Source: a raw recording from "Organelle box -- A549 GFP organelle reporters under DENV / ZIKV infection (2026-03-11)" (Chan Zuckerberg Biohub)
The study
Live A549 human lung adenocarcinoma cells, each well carrying one GFP-tagged organelle marker, were imaged in 3D every 6 hours on a spinning-disk confocal in two uninfected wells, one Dengue-virus well and one Zika-virus well.

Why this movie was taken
It is one of 35 fields filmed with this marker (17 uninfected, 9 Dengue, 9 Zika), collected so that organelle reporters can be compared with and without infection; nobody chose it for what it shows. Left: GFP-tagged EDC4, a marker for P-bodies, as a maximum projection that may not span the cells' whole depth, reduced in size, gamma 0.7, brightest parts may saturate. Right: one plane of label-free phase, reconstructed from brightfield. 0.353 µm per pixel. Four frames, at 0, 6, 12 and 18 h after the first frame; filming began a few hours after virus was added to the infected wells. Cells can move, divide or detach unseen between frames. Contrast is fixed; bleaching, drift and focus are uncorrected. Machine-predicted nucleus and membrane channels are not shown. Fields of one well may overlap.

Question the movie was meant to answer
Without virus, how are the EDC4 signal and the cells' number, shape and arrangement distributed over 18 h, and do they change?

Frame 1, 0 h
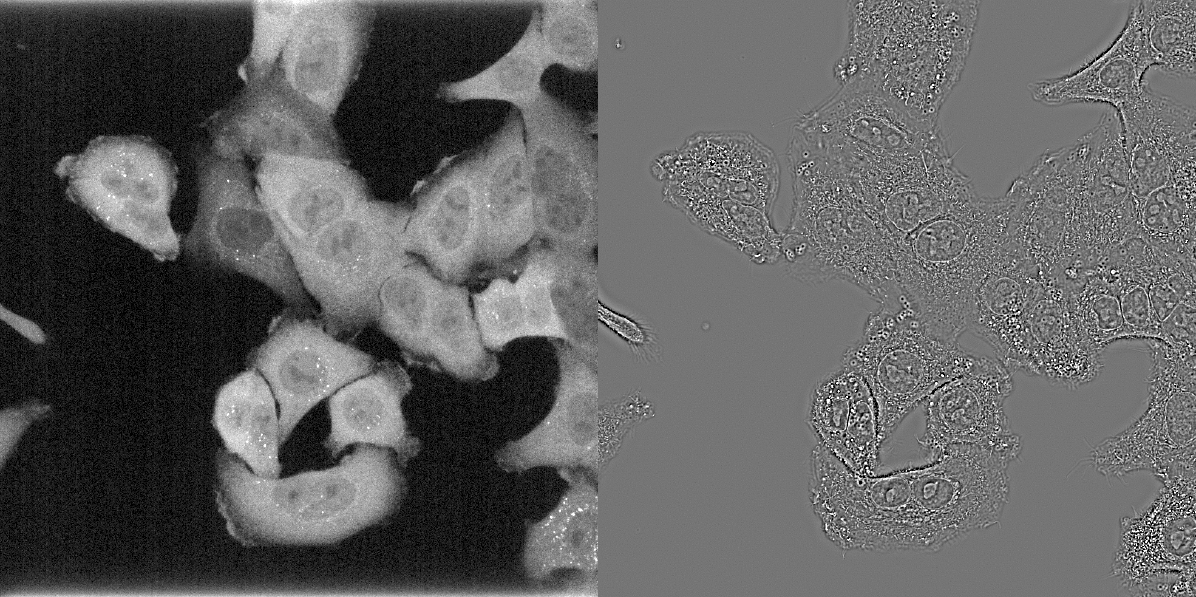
These A549 cells carry GFP-tagged EDC4, a scaffold thought from other work to gather the decapping enzyme DCP2 and its regulators, such as DCP1, so that mRNAs can lose their 5′ cap and be degraded [PMC13103063]. EDC4 can be soluble in the cytoplasm or concentrated in P-bodies, condensates of untranslated mRNA and decay proteins that grow or dissolve as translation, stress and the cell cycle shift. Flavivirus RNA associates with P-body proteins [PMC13336449], so this uninfected field records how much the reporter and the cells vary without virus.

At the start most EDC4 is soluble: a diffuse haze fills each cytoplasm, is weaker over nuclei and weakest over what are probably nucleoli. Some of the nuclear haze may be cytoplasm above and below, collapsed by the projection. P-bodies are small puncta, often near the nucleus, and their number differs sharply between cells: one cell at the lower right holds dozens, while several neighbours show few. Diffuse brightness also varies, probably through unequal reporter expression.

The cells are adherent and subconfluent, joined in an epithelial-like island with thin, ruffled free edges. A ring of four bodies encloses a bare gap of about 350 µm². Its left and bottom members each hold two nuclei, so each is either binucleate or a close pair; its upper and right members hold one each. One cell or pair stands almost alone. Phase shows intact nuclei with nucleoli and granular cytoplasm, with no obvious mitotic rounding.

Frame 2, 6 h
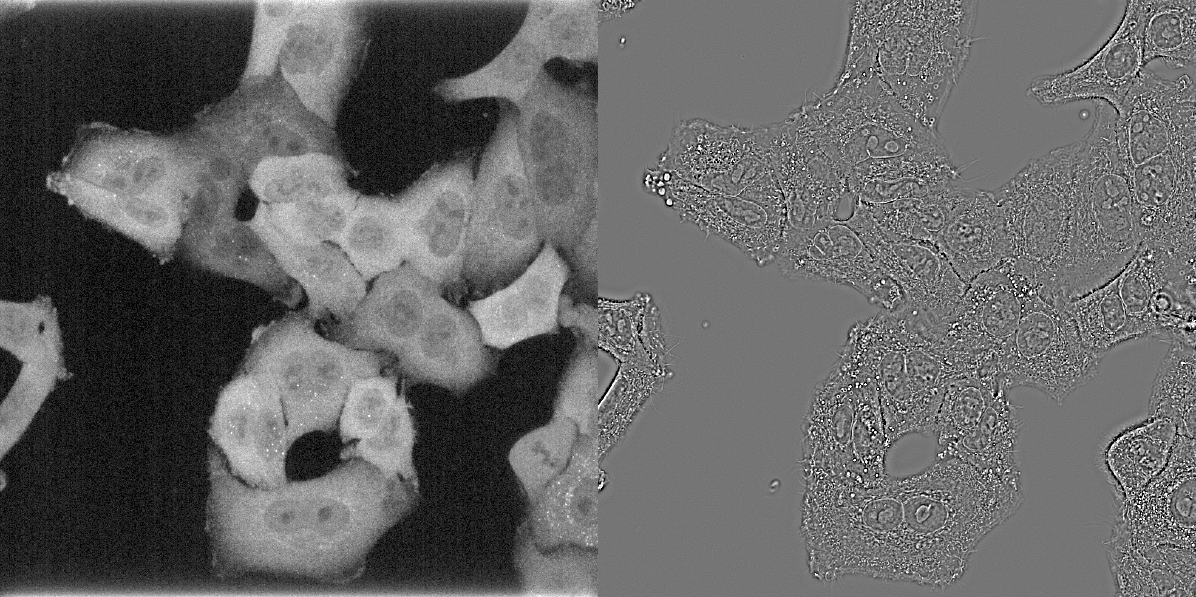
The population is growing and knitting together, as healthy uninfected A549 cells should. Where two large bright cells lay in the island centre, four smaller nucleated cells now sit; the ring's right-hand cell has two nuclei; and the dim cell left of centre, which had one large nucleus, now has at least two. The nuclei that can be followed in the island rise from 18 to about 23. Division is the likeliest cause, though those mitoses fell between frames. A cell near the lower right edge is probably in mitosis now: EDC4 is excluded from an irregular bar that looks like condensed chromosomes, no nuclear outline surrounds it, and the phase outline is thickened.

The ring's upper cell has gone from one round nucleus to two pressed together, with no partition visible between their cytoplasms, so nuclear division may have run ahead of cytokinesis or without it. The bottom cell keeps its two nuclei, favouring binucleation there.

The near-solitary cell shows a boundary between two nucleated cells, so it was probably already a pair; both have spread and joined the island. Spreading has made the ring's gap smaller (about 280 µm²) and smoother.

P-bodies persist in the ring and still number dozens in the lower-right cell, but look fewer or fainter in most cells. The suspected mitotic cell shows none, as expected because P-bodies dissolve around nuclear envelope breakdown in other cells [PMC3534667]; elsewhere focus could also explain the fainter puncta.

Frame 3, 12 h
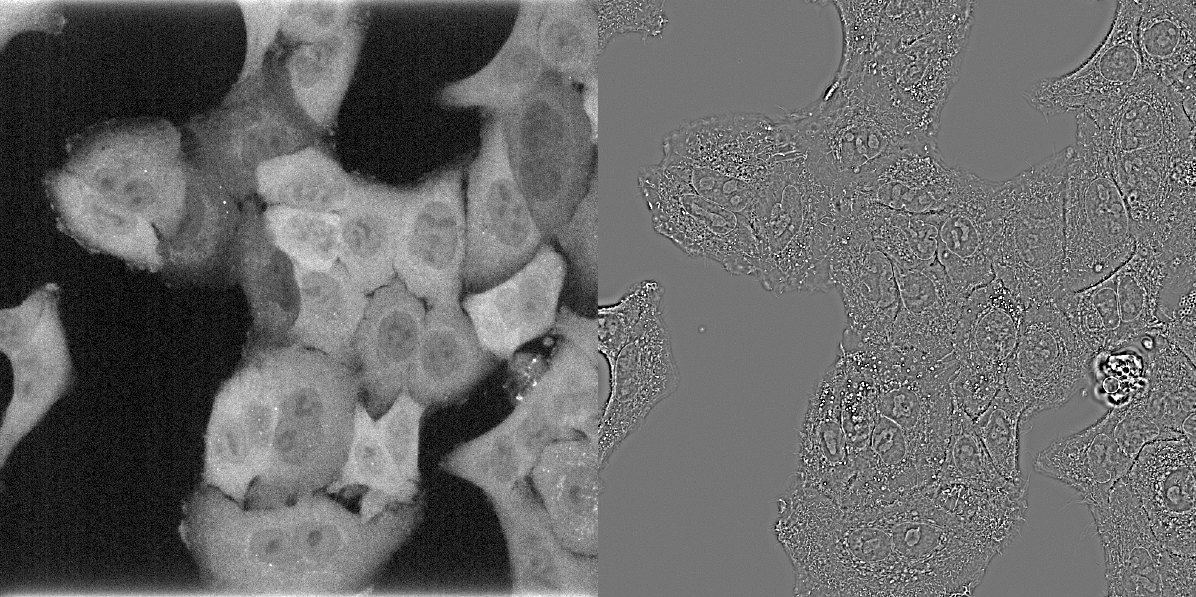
The island is closing its internal gaps, more by spreading than by division. The ring's upper cell has extended a thin, dim sheet over most of the bare space, leaving only slits against the bottom cell, and the small gap higher up has sealed too. Crawling and spreading into free space, probably by actin-driven lamellipodia, would explain this. The nuclei that can be followed in the island stay at about 23, while the share of the field covered by cells rises from about 64% to 71% in phase.

The bottom cell keeps two nuclei with no partition, strengthening the binucleate reading, and the upper cell's two nuclei also remain side by side in one cytoplasm.

Where the suspected mitotic cell lay at lower right, two interphase nuclei now sit near a pointed, spreading edge. This supports a completed division, although the daughters cannot be traced with certainty.

A refractile, granular cluster has appeared between the right-hand cells, probably a dying cell or debris that settled there. Its bright EDC4-channel spots may be aggregated reporter or autofluorescence, so they should not be counted as P-bodies.

Puncta are fewer in the ring's left and upper cells. The left one has kept the same two interphase nuclei, so a recent mitosis does not explain its loss. P-bodies persist in the lower-right cell but are fainter there too, which suggests that focus or imaged depth contributes, alongside any real dissolution.

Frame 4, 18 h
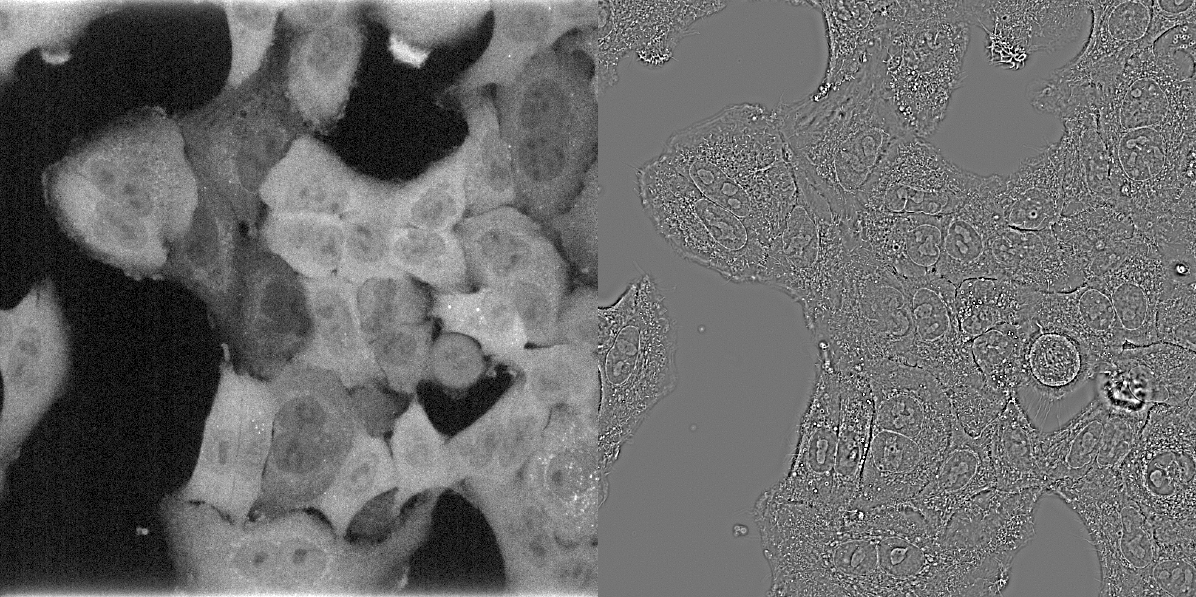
The uninfected island keeps dividing and rearranging. Right of the island centre, the cell with one large nucleus at 12 h has been replaced by two adjoining cells with clearly smaller nuclei, very probably its daughters. Beside the central pair a cell about 18 µm across has rounded up, with a bright phase rim; probably it is the pair's right-hand cell entering mitosis. Its EDC4 is smooth, with no clear nuclear boundary or P-bodies, as expected after nuclear envelope breakdown. Thin fibres cross the bare space beside it; if they are its retraction fibres, they favour mitotic rounding over detachment, though the latter is not excluded. Two nucleated cells now sit where its left neighbour was, perhaps daughters of an unseen division.

The ring's left pair now shows a clear straight boundary between two nuclei that were already there at 0 h, so this is an older pair becoming easier to resolve. The upper and bottom cells each keep two nuclei without a partition.

The bright cell right of the ring has met the lower-right group, bridging the bare channel and cutting off its upper end as an enclosed gap, widened slightly where the rounded neighbour withdrew.

P-bodies are again clear in the right-hand cell of the ring's left pair and at lower right, while most other cells stay diffuse. Assembly or better focus could explain this.

The 12 h refractile cluster remains in phase but has lost its bright EDC4-channel spots. New bright, branching clumps near the top sit on the free margins of cells, so they are probably piled-up ruffles or retracting edges rather than debris.

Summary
EDC4 is thought to help organise mRNA decapping, and can be soluble in the cytoplasm or concentrated in P-bodies, condensates of untranslated mRNA and decay proteins. In these uninfected A549 cells most reporter stayed diffuse and weaker over nuclei throughout, while P-bodies remained a minority feature that differed between cells.

At 0 h the cells formed a loose island with a ring around a bare gap; one lower-right cell held dozens of P-bodies. By 6 h the near-solitary left-hand pair had joined the island and nuclei had multiplied at its centre and in the ring, probably through unseen divisions, while one lower-right cell was probably in mitosis. By 12 h spreading had nearly closed the ring's gap, two interphase nuclei lay where the suspected mitosis had been, and a refractile cluster, probably a dying cell or debris, had appeared. By 18 h a large-nucleus cell near the centre had become two, another cell had rounded with smooth EDC4, probably in mitosis, and a bridging contact had cut off part of the bare channel as a new enclosed gap. Puncta grew fewer or fainter up to 12 h, then were clearer again in one cell of the ring's left pair and at lower right.

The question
The movie answers this partly. Cell number and arrangement change clearly: the nuclei that can be followed in the island go from 18 to about 23, 23 and at least 25, and the share of the field covered by cells in phase rises from about 58% to 78%, so gaps fill and cells pack together. Shapes range from broad and flat to wedge-like, with one rounded cell at 18 h. EDC4 stays mainly cytoplasmic and diffuse, with unequal brightness and no field-wide shift into puncta. Its median diffuse signal falls by about 13% over 18 h, and by about 7–14% in two other uninfected fields; bleaching, flatter cells or lower expression could each contribute. P-bodies vary between cells and times, but their contrast fell and partly recovered even in the P-body-rich cell, so focus and projection depth prevent a firm count. Six-hour gaps hide lineages and entries from outside, so growth by division is likely but not proven. One field gives no spread between wells and no infected comparison.

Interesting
1. The ring's bottom cell keeps two nuclei without a partition for 18 h, and the upper cell goes from one nucleus at 0 h to two by 6 h, still unpartitioned at 18 h. This could mean failed cytokinesis. Whether such cells then arrest is disputed: disrupted cytokinesis can activate p53 through extra centrosomes [PMC5287111], yet other work finds no general tetraploidy checkpoint [PMC554097]. I am fairly confident of binucleation in the first, moderately in the second. Test with membrane and DNA labels, frequent imaging and p21 staining.

2. P-body number does not simply follow diffuse EDC4: the P-body-rich lower-right cell is not the brightest, and bright wedge-shaped cells show few puncta. Two other uninfected fields, one per well, each contain a few cells packed with puncta over an unusually dim haze, in all four frames, so puncta-rich cells are part of the uninfected range. Cell state, partitioning of EDC4 or available untranslated mRNA may matter more than reporter level. Moderate confidence. Test with 3D single-cell counts, DDX6 or DCP1A staining and translation measurements.

3. In other cells P-bodies increase through S phase, dissolve around mitosis and are fewer in daughters [PMC3534667]; the two suspected mitotic cells here lack puncta, which fits. The thinning and return in the ring's left pair does not need mitosis, because it keeps the same two nuclei throughout, and focus could do the same. Low confidence. Test with a cell-cycle reporter and full-depth stacks every few minutes.

